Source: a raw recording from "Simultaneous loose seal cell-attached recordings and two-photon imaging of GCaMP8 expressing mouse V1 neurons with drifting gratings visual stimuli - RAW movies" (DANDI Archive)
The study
The authors test jGCaMP8 calcium sensors in layer 2/3 neurons of mouse primary visual cortex, comparing fluorescence with action potentials recorded by a loose-seal pipette from one neuron in the field.

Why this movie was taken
It is one of many recordings collected to relate sensor signals to spikes. A male, lightly anaesthetized mouse expresses jGCaMP8m (AAV, synapsin promoter; brighter when calcium rises) in cell bodies and neuropil, about 142 µm deep. The pipette-recorded putative pyramidal neuron lies about 65% from the left and 44% from the top of each panel. Top panel: fluorescence, fixed contrast. Bottom panel: dF/F against each pixel's 25th percentile in this clip, black -12.9% to white +81.6%. Full-field gratings (0.05 cycles/degree, 1 Hz) drift before the opposite eye: 180 deg at 1.8-3.8 and 5.8-7.8 s, 90 deg at 9.8-11.8 s, 360 deg at 13.8-15.8 and 17.8-19.8 s, 135 deg at 21.8-23.8 and 25.8-27.8 s, 45 deg at 29.8-31.8 s. The 32.8 s clip is an excerpt; 20 raw frames (122 Hz) are averaged per frame, about 0.16 s each, so faster changes are blurred. Lightly smoothed; motion and bleaching uncorrected. Pixels 0.42 µm.

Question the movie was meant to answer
Does fluorescence change in the recorded neuron, other cells or neuropil, and how does any change relate in time to the gratings and to spikes?

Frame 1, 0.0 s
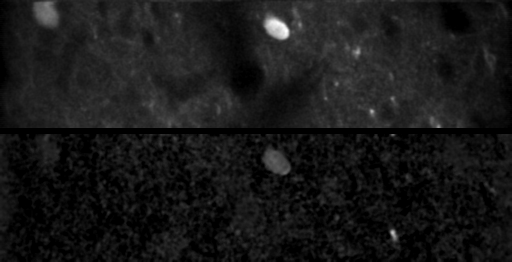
This is a patch of layer 2/3 in mouse visual cortex, where neuronal cell bodies sit in a mesh of axons, dendrites and synapses (neuropil). Action potentials open voltage-gated calcium channels, calcium enters, and jGCaMP8m binds it and brightens, fading as calcium is pumped out and buffered. Many neurons here are known to prefer particular grating orientations or directions, so the drifting gratings will test which cells and processes respond, while the pipette supplies spike times that these images cannot show.

No grating is on yet, so any activity now is spontaneous or left over from before the excerpt. The brightest soma, up and to the left of the recorded neuron's stated position, stands about 17% above its own low baseline, so its calcium may be raised. Its evenly filled body could reflect strong expression with sensor in the nucleus, so raw brightness alone does not mean firing. The filled soma at the far left sits at about its baseline. One small spot in the neuropil, perhaps a bouton, spine or piece of dendrite, is strongly elevated, suggesting a local or passing calcium event. The recorded neuron does not stand out, and most neuropil lies slightly below its usual resting level. Large dark areas are probably vessels or their shadows; smaller round ones may be weakly labelled somata.

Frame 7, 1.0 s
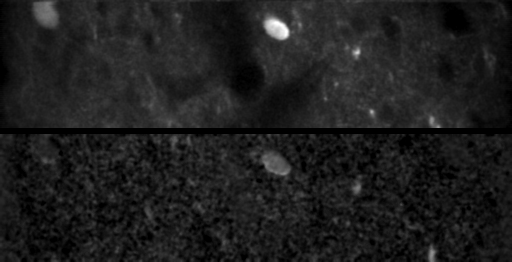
Before any grating appears, the neuropil is active on its own. A weak, widespread rise around 0.5 s largely subsides by 1.0 s, consistent with many axons and dendrites being active together. Loosely synchronized spontaneous input is known in lightly anaesthetized cortex, but a slight tissue shift could contribute: the brightest soma and the far-left soma both show edge-weighted change at about this time.

Small processes also flash individually. The initially bright spot fades within about 0.3 s, in line with jGCaMP8m's fast decay. One punctum left of the central dark region brightens at 0.2 s and again at 0.7-0.8 s, and a short process nearby peaks at 0.8 s and has mostly faded by 1.0 s. These are probably boutons or dendritic segments.

The brightest soma stays modestly elevated without a clear new transient. The recorded neuron shows no distinct rise; the punctum brightening near it need not belong to it.

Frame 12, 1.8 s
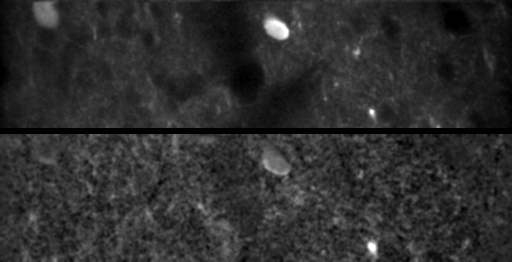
The neuropil becomes more active just as the first grating (180 deg) is due, but some of this activity starts beforehand and so is spontaneous. A short process left of the central dark region and a small patch beside the brightest soma brighten at 1.6 s. A punctum below and to the right of the recorded neuron starts to rise at 1.6 s and is strongly bright by 1.8 s. It is probably a bouton, spine or dendritic segment receiving a burst of spikes or input.

By 1.8 s a weaker rise spreads through most of the neuropil, consistent with many axons and dendrites being active together. Its onset is too close to the stimulus to separate an early visual response from spontaneous input.

The paired bright and dark soma edges at 1.1 s are brief tissue movement, largely gone by 1.5 s, not calcium entry. The brightest soma keeps its modest elevation, and the recorded neuron shows no distinct transient.

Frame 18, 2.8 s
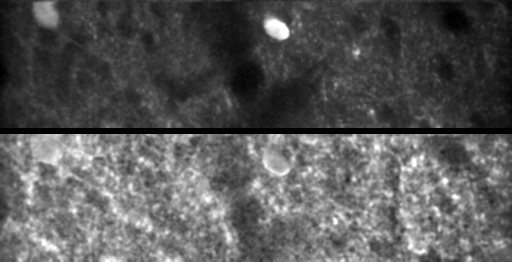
The neuropil now responds strongly, probably to the 180 deg grating. Calcium rises weakly by 2.0 s, clearly by 2.1 s, and peaks around 2.6 s at some 36% above its pre-grating level, barely easing by 2.8 s with the grating still drifting. A rise within about 0.3 s of onset, far larger than the spontaneous one, fits visually recruited axons and dendrites, though one trial cannot exclude coincident spontaneous activity. The dark, probably vascular areas change much less.

Both filled somata respond too. The far-left soma brightens throughout its body, from about 10% to 50% above baseline between 1.8 and 2.8 s, and the interior of the brightest soma climbs from about 28% to 48%. Both cells are so bright at rest that haze from surrounding neuropil is too small to explain these rises, so they are probably firing. The lower rim of the brightest soma, brighter than the rest, may include a slight position shift, but its centre rises as well.

A thin oblique process running from near the base of the far-left soma lights up at 2.5-2.6 s and then dims slightly; it may be one of its dendrites or a passing neurite. The punctum below the recorded neuron fades by 2.1 s as the neuropil rises, so its event was separate. No distinct transient stands out at the recorded neuron.

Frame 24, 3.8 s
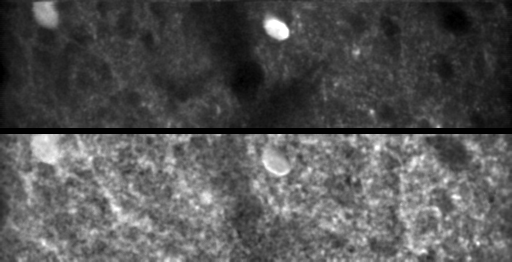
The network response eases while the 180 deg grating is still drifting, but most of it persists. Neuropil calcium slips from its peak to about four-fifths of it by 3.1-3.4 s, then recovers partly by 3.8 s. Because jGCaMP8m decays quickly, this sustained signal implies continued activity in axons and dendrites. Adaptation, synaptic depression or inhibition could explain the dip, and the recovery about 1.2 s after the peak could reflect the 1 Hz stimulus cycle.

The two filled somata behave differently: both keep climbing to the end of the grating, the far-left soma to about 65% and the brightest soma to about 55% above baseline. This suggests sustained firing with calcium accumulating; nuclear calcium, if the nucleus holds sensor, could also prolong the signal. The oblique process near the base of the far-left soma remains visible, and a short stretch of it flares at 3.6 s and persists at 3.8 s. This fits a dendrite of that cell, but continuity is unproven.

At lower right, a ring around a darker centre at 3.8 s may be cytoplasm around a nucleus. The recorded neuron shows no distinct transient.

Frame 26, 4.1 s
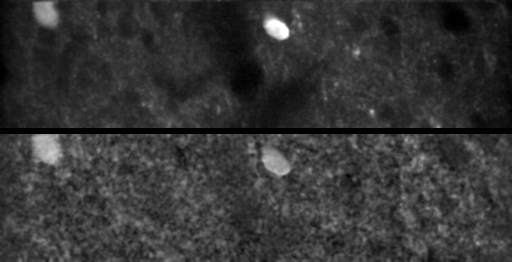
The neuropil's calcium collapses as the 180 deg grating ends, falling slightly by 3.9 s and to about a third of its response by 4.1 s. This supports the idea that visual drive was sustaining activity in these axons and dendrites. Once spiking drops, extrusion and buffering would clear calcium within a few hundred milliseconds. Both sides of the field fall together, and a vertical process on the right remains bright at 3.9 s. One trial cannot exclude a coincident end of spontaneous activity.

The far-left soma loses only about a fifth of its signal by 4.1 s, while the oblique process near its base dims at 3.9 s and is lost by 4.1 s. If they belong to one cell, slow somatic clearance, perhaps with nuclear calcium, explains this better than continued firing; thin dendrites generally clear calcium faster.

The ring at lower right also fades. The brightest soma starts to dim through its body, from about 55% to 45% above baseline, so its calcium too outlasts that of the neuropil. The recorded neuron shows no distinct transient.

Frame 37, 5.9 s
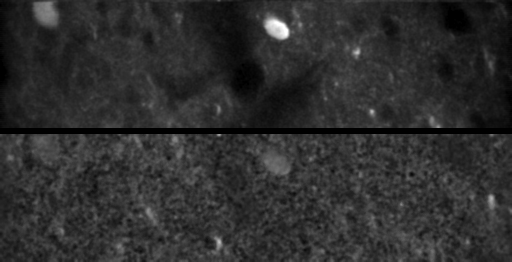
The network falls quiet between gratings, then becomes active again as the second 180 deg grating begins. Neuropil calcium drops further to near rest by 4.4-4.6 s and stays low until 5.6 s. This quiet supports the grating having sustained much of the earlier activity.

The far-left soma fades smoothly, halving in about 0.7 s and reaching about a fifth of its peak by 5.6 s, at least twice as slow as the neuropil. That is slow for jGCaMP8m and fits lingering somatic or nuclear calcium, though declining firing could contribute. The brightest soma fades gradually over the same period, from about 45% to 22%, as expected after a grating response of its own.

Isolated puncta still flash, including one below and right of the recorded neuron at 4.8-4.9 s, probably spontaneously active boutons or dendritic segments. By 5.9 s neuropil rises broadly and several short processes light up, perhaps an early visual response, but too close to onset to exclude spontaneous input. The recorded neuron shows no distinct transient.

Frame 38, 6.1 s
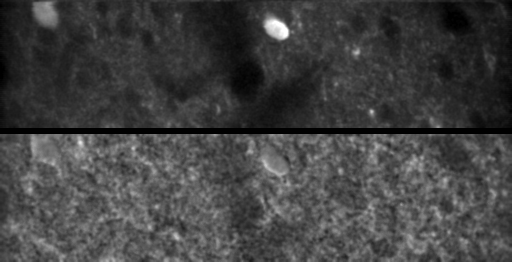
The neuropil responds again, about 0.3 s after the second 180 deg grating began. Calcium steps up across nearly the whole field between 5.9 and 6.1 s, from about 7% to 21% above baseline, while the central, probably vascular, dark areas change less. The first 180 deg grating was followed by a clear rise at a similar delay, so the repeat strengthens the case that vision recruits these axons and dendrites, though two trials cannot exclude coincident spontaneous activity. The rise at 5.9 s was slight beside this one.

The short processes that flashed at 5.9 s, left of and below the central dark region and at the far right, have faded or no longer stand out, so their brief events probably preceded the shared response.

Both filled somata brighten through their bodies as well, the far-left one from about 15% to 30% and the brightest from about 24% to 31%, suggesting that they resume firing. Their bright rims may include a slight position shift, but the interiors rise too. The recorded neuron shows no distinct transient.

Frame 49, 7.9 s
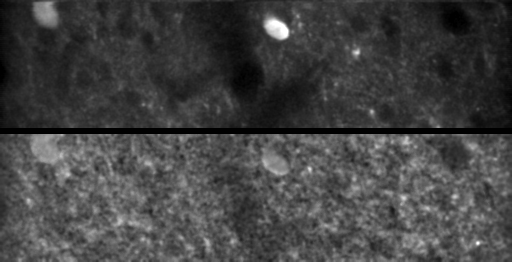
The neuropil repeats its earlier response to the 180 deg grating: calcium climbs further to a broad maximum at 6.4-6.9 s, loses about a quarter by 7.2-7.4 s, recovers slightly at 7.7 s and dips again by 7.9 s. A dip and partial recovery during drift also occurred in the first trial, with a similar spacing of just over a second. That repetition favours a stimulus-linked change in drive over a chance ending: the 1 Hz cycle could contribute, as could adaptation, synaptic depression or inhibition. The grating ended only about 0.1 s ago, so offset clearance cannot yet be judged.

The far-left soma stays at about 40-46% as the neuropil eases, again suggesting continued firing or slow somatic or nuclear clearance. The brightest soma rises through its body to about 40%, a second response, smaller than its first. The vertical process on the right, elevated in the first trial, also lights up again.

Other elements follow their own timing: a short structure at the lower right flares only at 7.2 s, probably a brief burst in a dendrite or bouton, while a far-right punctum stays bright from about 6.6 s. Near the recorded neuron's position, a roundish area brightens less than the surrounding neuropil; no distinct somatic transient appears.

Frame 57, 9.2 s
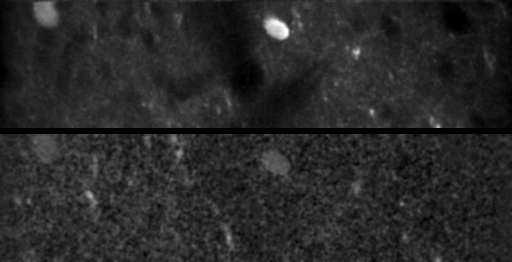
The network quiets after the second 180 deg grating, repeating the first offset. Neuropil calcium falls sharply from 7.9 to 8.0 s, is low across most of the field by 8.4 s, and is lowest around 8.7 s. Two similar offsets strengthen the case that visual drive was sustaining activity in these axons and dendrites; jGCaMP8m then dims as calcium is cleared. The right side lags slightly, still a little raised at 8.4 s.

The far-left soma dims gradually and remains faintly elevated at 9.2 s, again favouring slow somatic or nuclear clearance over continued strong firing. The brightest soma fades too.

Against this quiet background, single processes flash before the next grating, so these events are probably spontaneous: several at 8.4 s, others at 9.0 s, and by 9.2 s two aligned segments below the far-left soma, perhaps one dendrite. A weak neuropil rise accompanies them at 9.0 s. Two neighbouring small structures beside the recorded neuron brighten in turn, one at 8.5 s and the other faintly at 9.2 s, but their owner is unknown; no distinct somatic transient appears.

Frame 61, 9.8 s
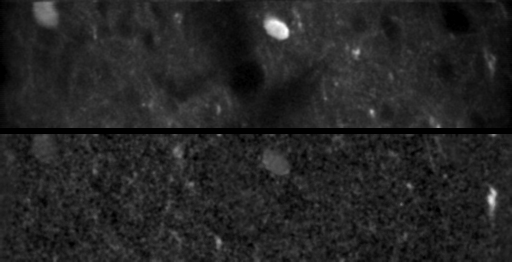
The network stays quiet in the last half second before the 90 deg grating, while individual processes keep firing on their own. The weak neuropil rise around 9.0-9.2 s subsides by 9.3 s and does not build again by 9.8 s. The aligned segments below the far-left soma also go dark by 9.3 s, so their event was brief.

Other elements take turns. The small structure beside the recorded neuron peaks at 9.3 s and fades by 9.5 s, a punctum left of the central dark region flashes at 9.7 s, and another below it brightens at 9.5 and 9.8 s. A far-right process brightens at 9.5 s, dims, then flares strongly at 9.8 s, probably from a burst in a dendrite or axon. Since grating responses here lagged onset by about 0.3 s, this flare is probably spontaneous.

The far-left soma keeps fading slowly, consistent with residual clearance. The brightest soma is steady apart from movement-like rims at 9.7 s. The recorded neuron shows no distinct transient.

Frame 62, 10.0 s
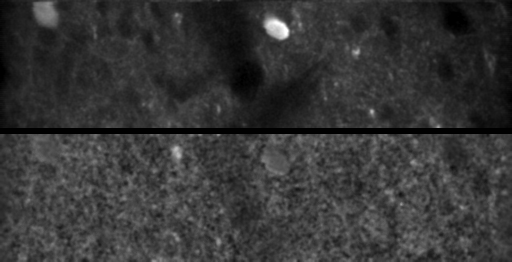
The neuropil switches on abruptly, about 0.2 s after the 90 deg grating begins. Calcium rises across nearly the whole field in a single step from the quiet of 9.8 s, probably because the grating recruits many axons and dendrites together. The central, probably vascular, dark areas brighten less, which argues against stray stimulus light adding evenly to the image. The onset resembles those at 180 deg, so this mixed population of processes appears to respond to both directions, although spontaneous input could still contribute to this first 90 deg trial.

The far-right process is no longer bright, so its strong flare ended as the shared rise began, supporting a separate, brief burst. A small structure up and to the left of the central dark region brightens above the surrounding neuropil.

The far-left soma starts to brighten too, by about 9%, but no more than the neuropil, so it is too early to call this its own response. The brightest soma barely changes. The recorded neuron's area rises no more than its surroundings, giving no sign of a distinct somatic response.

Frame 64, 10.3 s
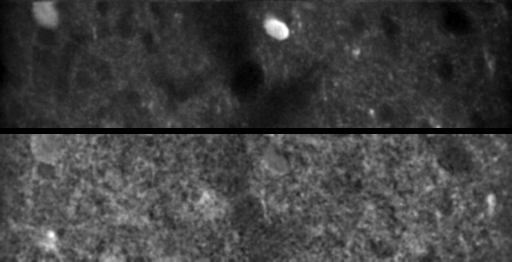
The neuropil's response to the 90 deg grating keeps building after its abrupt onset: calcium rises further at 10.2 and 10.3 s on both sides of the central, probably vascular, dark area, which stays low. This suggests continuing recruitment of axons and dendrites, with each spike's calcium adding to what has not yet cleared.

Individual elements join at different moments. A punctum below the far-left soma, with a fainter halo, switches on strongly at 10.2 s and is slightly dimmer at 10.3 s, probably a burst in a bouton or dendritic segment. By 10.3 s a patch left of the central dark region and a thin process to its right stand out, and a far-right process, probably the one that flared at 9.8 s, brightens again. The small structure that led at 10.0 s has already faded.

The far-left soma now brightens through its body, suggesting it fires at 90 deg too, though neuropil may contribute. The recorded neuron shows no distinct transient.

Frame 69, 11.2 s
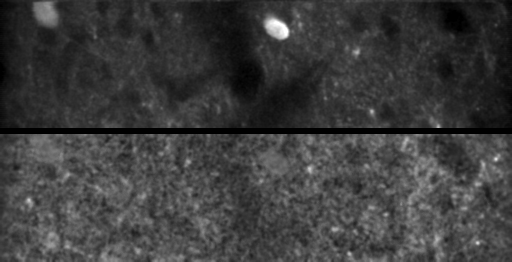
The neuropil's response to 90 deg peaks and begins to decline with the grating still drifting. Calcium is highest around 10.5 s, about 0.7 s after onset, and eases by 10.8 to 11.2 s, most clearly left of the central, probably vascular, dark area. Decline during stimulation, as in both 180 deg trials, suggests drive is weakening, perhaps through adaptation, synaptic depression or inhibition, although one 1 Hz cycle has just passed. The right side stays patchily elevated, so its processes are probably still active.

Individual elements hand over quickly. The far-right process and the thin process beside the dark area drop out by 10.5 s, while the patch to its left lasts until 10.7 s. A punctum near the far-left edge stays bright from 10.5 s, suggesting repeated spiking, whereas a short process on the right flares only at 10.8 s.

The far-left soma stays modestly raised without the prolonged climb seen in the first 180 deg trial, perhaps a weaker response to 90 deg. The recorded neuron shows no distinct transient.

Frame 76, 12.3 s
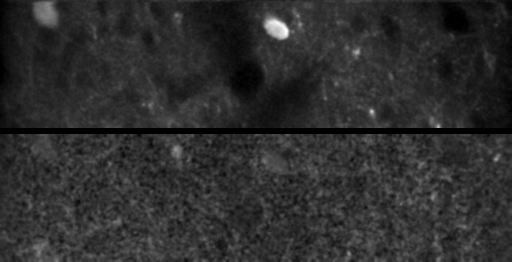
The neuropil shows a modest resurgence late in the 90 deg grating, then shuts down as the grating ends. Calcium recovers somewhat by 11.5 s, about one second after the 10.5 s peak, so the earlier decline was not steady adaptation alone. Similar late recoveries in both 180 deg trials make modulation by the 1 Hz drift more likely, without proving it. By 11.8 s the signal is already falling, and by 12.1-12.3 s only about a quarter of the peak remains. A third similar offset supports visual drive sustaining this activity, with jGCaMP8m dimming as calcium is cleared.

On the far right, a branching process beside a dark area lights up over 11.3-11.5 s and is largely lost by 12.0 s, probably a dendrite or axon active during the grating. After offset, a punctum near the far-left edge flares at 12.0 s, and a small structure left of the brightest soma at 12.1 s, already fading by 12.3 s. These may be spontaneous or offset-driven bursts.

The far-left soma dims gradually. The recorded neuron shows no distinct transient.

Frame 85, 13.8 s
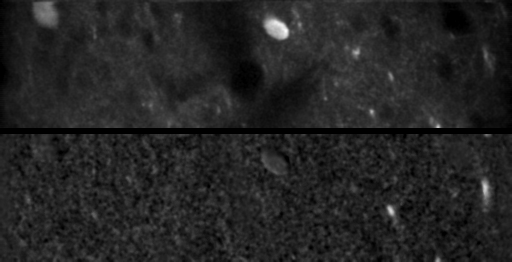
The network finishes quieting after the 90 deg grating, while single processes keep firing by themselves. The slight neuropil residue at 12.3 s shrinks by 12.5 s and is gone by 12.8 s, apart from a faint rise at 13.4 s. The far-left soma fades to near baseline.

Against this quiet, a small structure left of the brightest soma, which flared at 12.1 s, brightens again several times between 12.8 and 13.6 s, suggesting repeated bursts in one bouton or dendritic segment. An oblique process left of the central dark area lights up only at 12.5 s. At 13.8 s a far-right process and a shorter one below and right of the recorded neuron flare strongly; the shorter one, and a process at or beside the far-right one, had also flared at 12.6 s. The 360 deg grating is only just due, so these bursts are probably spontaneous, especially as neuropil shows no shared rise.

The brightest soma stays slightly raised. The recorded neuron shows no distinct transient.

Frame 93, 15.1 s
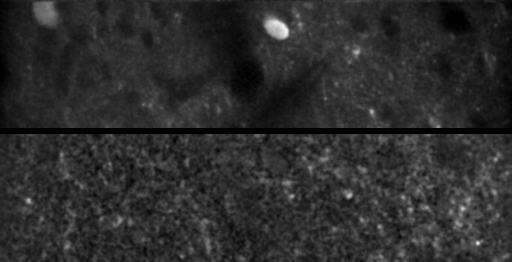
The neuropil responds to the 360 deg grating, as it did to 180 and 90 deg, but weakly: about 14% above its pre-grating level at best, well under half of the first 180 deg response. Calcium is low at 13.9 s, has risen across the field by 14.3 s and peaks around 14.4-14.6 s, probably as the grating recruits many axons and dendrites. It drops by 14.8-15.1 s with the grating still drifting, again suggesting waning drive, though the 1 Hz cycle could contribute.

The far-left soma rises by only about 5%, less than the neuropil and unlike its prolonged climb at 180 deg. These gratings share an orientation but move oppositely, so the cell could be direction-selective. The whole network responds less here too, however, so adaptation or a change of brain state would also fit; one trial cannot settle this.

Puncta near the far-left edge and at lower right stay active, while one below the brightest soma flares at 14.9 s, probably a brief burst. A small structure beside the recorded neuron brightens from about 14.6 s, without a distinct somatic transient.

The two processes that flared at 13.8 s are dim again at 13.9 s, before the shared rise. The tissue barely shifts between those moments, so these were probably brief events of their own.

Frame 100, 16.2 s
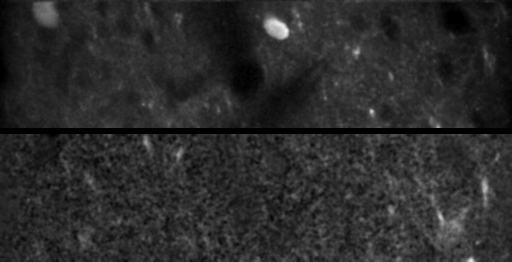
The neuropil rallies late in the 360 deg grating, then quiets at its end. Calcium rises again at 15.4 s, most strongly on the right, about 0.8 s after the 14.6 s peak. With the similar late rise at 90 deg, this strengthens the case for modulation by the 1 Hz drift, though decline starts by 15.7 s, just before offset. By 16.1 s shared activity is low.

Individual processes then flare. Aligned oblique segments below and right of the far-left soma light up at 16.1 s and largely fade by 16.2 s. At 16.2 s two branches at lower right converge on a diffuse patch, probably dendrites meeting a soma or branch point of one firing cell, and a far-right process brightens too. Without clear soma edges, movement is a less likely cause; spontaneous or offset-driven bursts fit.

A small rounded patch beside the recorded neuron brightens at 15.4 s and fades by 15.7 s; its owner is uncertain, so this is not a secure somatic response.

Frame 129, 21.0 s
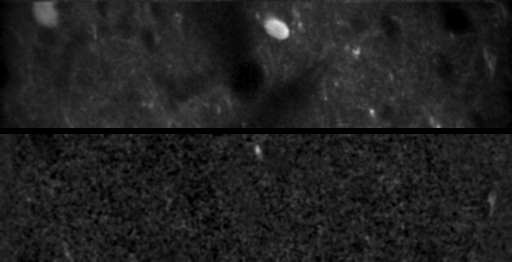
The network quiets after the first 360 deg grating while a few cells fire alone, then responds to the second. At lower right the diffuse patch resolves into a ring with a darker centre at 16.7-16.9 s, fits a soma with a sensor-poor nucleus, and outlasts its branches, fading by 17.2-17.4 s as expected if a soma clears calcium more slowly than thin dendrites. A faint rounded patch below the central dark region appears at 17.7-17.9 s, perhaps another soma. Both precede the grating response and are probably spontaneous.

Neuropil calcium is low at 17.1 and 17.9 s, raised across the field from 18.4 to 19.5 s, reduced but still elevated at 20.2 s, and low by 21.0 s. It rises about 14%, as in the first 360 deg trial, which strengthens the case that vision recruits these axons and dendrites. Puncta at the far left and lower right are bright again, probably boutons or dendritic segments active in both trials.

The far-left soma again rises less than the neuropil. Weak responses in two 360 deg trials, against strong ones in both 180 deg trials, are compatible with direction selectivity, but the neuropil response has shrunk as well.

Between gratings, one small structure beside the recorded neuron flares at 17.1 s and a neighbouring punctum at 16.7 and 17.9 s, probably spontaneously. A rounded patch there brightens at about 19.3 s, but ownership remains uncertain, so it is not a secure somatic response.

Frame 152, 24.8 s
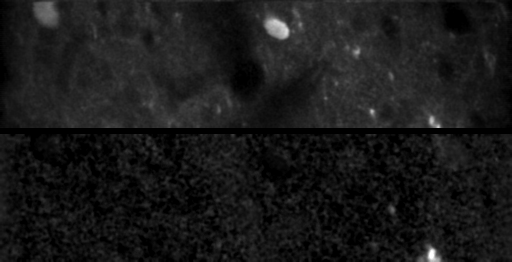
The neuropil responds to 135 deg too, but weakly. After a brief spontaneous rise at 21.5 s it is quiet at 21.6-21.8 s, rises by 22.0 s and reaches a field-wide elevation of about 10% by 22.1-22.3 s. It holds until 23.1 s, then falls, with a small bump at 23.9 s, and is low by 24.3 s. So this mixed population of axons and dendrites has now responded to every direction shown so far.

A structure at the lower edge stands out from this shared response: it is silent at 21.8 s, switches on at 22.1 s, and stays some 55-75% above baseline to 23.4 s, far above the neuropil. It dims late in the grating, rebounds at 23.9-24.1 s and is nearly dark by 24.6 s. A ring with a darker centre lies beside it in raw fluorescence, so it may be part of one neuron preferring 135 deg, but one trial cannot show tuning. A separate small punctum next to it flares at 24.8 s, well after the grating, probably spontaneously.

The far-left soma rises by under 10%, no more than the neuropil. By 24.8 s neuropil lies about as low as at the start of the excerpt, so this looks like a lull in ongoing activity rather than bleaching. The recorded neuron shows no distinct somatic transient.

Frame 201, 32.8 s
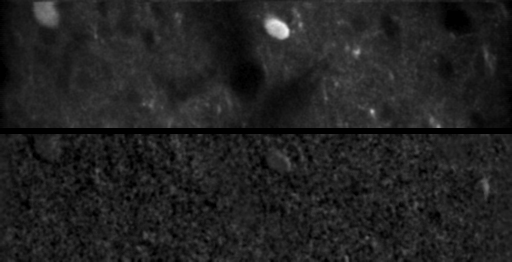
The network responds to the second 135 deg grating and then to 45 deg. Neuropil calcium starts up at 25.7 s, as the grating was just due, is clearly raised by 26.2 s, peaks again at 27.9 s around offset and is low by 29.0 s. At 45 deg it rises from 30.0 s, peaks near 30.5 s, dips at 31.0 s, recovers by 31.6 s and is low by 32.5 s. The dip and recovery, about 1.1 s apart, again fit 1 Hz modulation.

The lower-edge structure that fired at the first 135 deg grating does so again, from 26.2 to 28.4 s at about 60-70%, yet at 45 deg it rises only as much as the neuropil. A response to both 135 deg trials but not distinctly to the others supports orientation selectivity.

Other cells fire alone. A soma-like patch with a process, below the central dark region, flares at 25.4-25.7 s before the grating response, so probably spontaneously. A rounded patch at lower left rises to about 50% at 28.2-28.4 s, just after offset; a ring at lower right brightens at 32.0 s and a patch left of the central dark region at 32.3 s.

The two filled somata rise only modestly, no more than the neuropil. The pipette detected the recorded neuron's only two spikes of this clip at 27.9 s. A faint brightening of roughly 10% relative to its surroundings appears there at 27.9-28.2 s, right in time but close to the noise.

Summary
In this patch of layer 2/3, spiking and synaptic input let calcium into axons, dendrites and somata, where jGCaMP8m brightens until calcium is cleared. The neuropil rises broadly in all eight grating trials, covering five directions, usually within about 0.3 s of onset. The rise above pre-grating level is about 36 and 33% at 180 deg, 23% at 90, 14% in both 360 trials, 10 and 17% at 135, and 23% at 45. The response dips during drift, often recovers about a second after its peak (3.8, 7.7, 11.5, 15.4, 31.6 s), and falls within about a second of offset. The dips therefore look partly like 1 Hz modulation rather than steady adaptation.

Both evenly filled somata respond to 180 deg. The far-left soma climbs to about 65% and the brightest soma to about 55% above baseline by 3.8 s, and both respond less at 5.8-7.8 s and little by 360 deg. Their signals halve in about 0.7 s, more slowly than the neuropil. A structure at the lower edge fires strongly in both 135 deg trials (22.1-24.1 and 26.2-28.4 s) and not distinctly in the others. Single processes, and a few soma-like patches (16.7, 25.6, 28.2 s), also flare between gratings.

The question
The movie answers this partly. Neuropil clearly changes in time with the gratings and is quiet at 4.8-5.6, 9.8, 13.8, 24.8 and 32.8 s. Near 25.7 s it starts to rise as the second 135 deg grating is only just due, so spontaneous activity may contribute there. The two filled somata respond most securely at 180 deg, in both trials, and the lower-edge structure at 135 deg, in both trials. The recorded neuron fired only two spikes in this clip, at 27.9 s, just after the second 135 deg grating ended, so its spiking does not follow the gratings here. Its area brightens by roughly 10% relative to the surroundings at 27.9-28.2 s: the timing fits, but the size is near the noise and the cell's outline is uncertain. Three spikes in another jGCaMP8m neuron of this dataset gave a rise of nearly 40%, so a larger, clearer signal is possible. Nearby puncta that flare at other times were not accompanied by spikes of the recorded neuron and probably belong to other cells. Two spikes are too few to relate sensor signal to spiking.

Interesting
1. The neuropil and both filled somata shrink their responses together, from the first 180 deg trial to the 360 deg trials, and partly recover by 45 deg. This could mean direction preference, adaptation or changing brain state; the recovery argues against bleaching alone. Because the whole field changes, direction selectivity of the far-left soma is a low-confidence reading. Many randomized repeats with neuropil subtraction would test it.

2. The filled somata dim slowly while neuropil falls faster. Nuclear sensor or strong calcium buffering by heavy expression could slow them; continued firing could too. Nuclear filling with GCaMP has been linked to an unhealthy state and longer decay, although filled cells can stay healthy and responsive with some constructs [PMC10062490]. Here both somata still respond. The slow decay is fairly sure, its cause is not. A nuclear marker, a nucleus-excluded sensor and spike recording from these cells would separate the causes.

3. Single processes flare without a grating response (a far-right process or close neighbours at 9.8, 13.8 and 32.8 s), and so do whole soma-like patches at 16.7 and 25.6 s. Apart from one brief jump of about 1 µm at 1.1 s the tissue holds nearly still, so these are probably spontaneous bursts of single neurons. Confidence is moderate to good; small focus shifts remain possible. Unaveraged frames with a static structural label, plus tracing to the parent cells, would test it.

